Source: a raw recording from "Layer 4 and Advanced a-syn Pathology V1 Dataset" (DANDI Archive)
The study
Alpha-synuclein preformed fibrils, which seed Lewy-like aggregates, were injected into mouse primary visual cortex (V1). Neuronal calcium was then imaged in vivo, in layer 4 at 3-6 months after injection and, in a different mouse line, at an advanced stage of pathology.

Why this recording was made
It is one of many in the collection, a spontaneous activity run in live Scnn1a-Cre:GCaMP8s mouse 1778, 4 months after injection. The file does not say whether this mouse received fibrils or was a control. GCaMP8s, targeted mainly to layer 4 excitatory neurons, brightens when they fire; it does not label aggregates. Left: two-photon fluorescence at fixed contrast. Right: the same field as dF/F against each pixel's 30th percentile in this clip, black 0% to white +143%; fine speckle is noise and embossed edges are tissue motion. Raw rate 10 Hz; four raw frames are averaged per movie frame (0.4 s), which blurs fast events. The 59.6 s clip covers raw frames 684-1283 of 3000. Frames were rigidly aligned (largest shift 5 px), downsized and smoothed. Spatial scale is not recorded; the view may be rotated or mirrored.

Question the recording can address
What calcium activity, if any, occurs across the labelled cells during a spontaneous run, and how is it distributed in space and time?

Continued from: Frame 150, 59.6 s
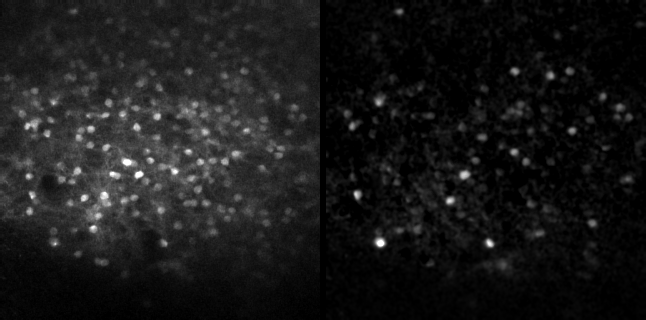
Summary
Layer 4 excitatory neurons fire when thalamic and local inputs drive them past threshold. Calcium then enters, and GCaMP8s reports it. Throughout this run, activity is sparse and its membership keeps changing. A few neurons lead at 0.0 s, and different neurons lead at 22.0, 31.6, 40.8 and 59.6 s. Many bouts last for seconds, probably through repeated spiking; some cells fire several separate bouts, and neighbours follow separate schedules.

Weak diffuse signal, up to about 15% above its resting level, repeatedly spreads between the somata. Long episodes run from about 12 to 15, 18 to 21 and 26 to 28 s; shorter ones come near 30.5, 34.5, 37, 41-42, 45, 49 and 51 s, and a more regional rise at 53-55 s. Lulls fall around 24-25, 32-33.6, 38.4-40 and 46-48 s. The diffuse signal probably reflects shared input raising calcium in fine axons and dendrites, which make up most of the neuropil in other V1 work (PMC5519560), although depth shifts could contribute. Some neurons light soma and branches together (22.8, 36.0, 44.8 s), consistent with back-propagating spikes. Their branches fade before the soma, probably through faster clearance. Near 53 s many cells change at once as the tissue moves, and sparse firing continues to the end.

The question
The movie answers this partly. It clearly shows spontaneous calcium activity: compact somata rise far above baseline and fall at different times, as comparing 0.0, 22.0, 40.8 and 59.6 s shows. Activity is distributed across the labelled population without an evident travelling wave or strong burst involving all cells. Weaker, broad rises are superimposed (12.0, 20.0, 34.4, 40.8 s), but their neural origin is less certain because focus can change the haze. They do not track the small sideways motion, which argues against that cause but not against depth motion. Motion makes faint signals unreliable at 31.6, 53.6 and 56.8 s. Spike counts and firing order within 0.4 s cannot be resolved. Unknown treatment and unlabelled aggregates prevent any conclusion about alpha-synuclein.

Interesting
1. The lower-border neuron bursts shortly before broad signal at 36.0 and 40.4 s. It may receive shared input earlier, or have a lower threshold. Confidence is low: it also fires as the haze falls (22.8 s), and over the whole clip its signal shows no clear lead. Testing onset lags across all 3000 raw frames against shuffled data, then stimulating this cell, would separate timing from causation.

2. The diffuse signal recurs every few seconds late in the clip, irregularly, perhaps following arousal or a slow cortical rhythm. Similar swings occur in another run of this mouse and, more weakly, in another mouse. Confidence is moderate that it recurs, low about cause. Simultaneous pupil, running and field-potential recordings, plus a calcium-independent reference fluorophore, would test state against depth motion.

3. Several border and edge somata are visible at 0.0 s, faint at 22.0 or 31.6 s, and visible again at 59.6 s. Much of this return happens near 53 s, together with motion and the dimming of many other cells. A shift in the imaging plane probably contributes, but a change in behavioural state could both move the brain and recruit a different set of neurons. Confidence is moderate for some shift, low for its share. Matching frames to a reference z-stack, or fast volumetric imaging with a running record, would decide.

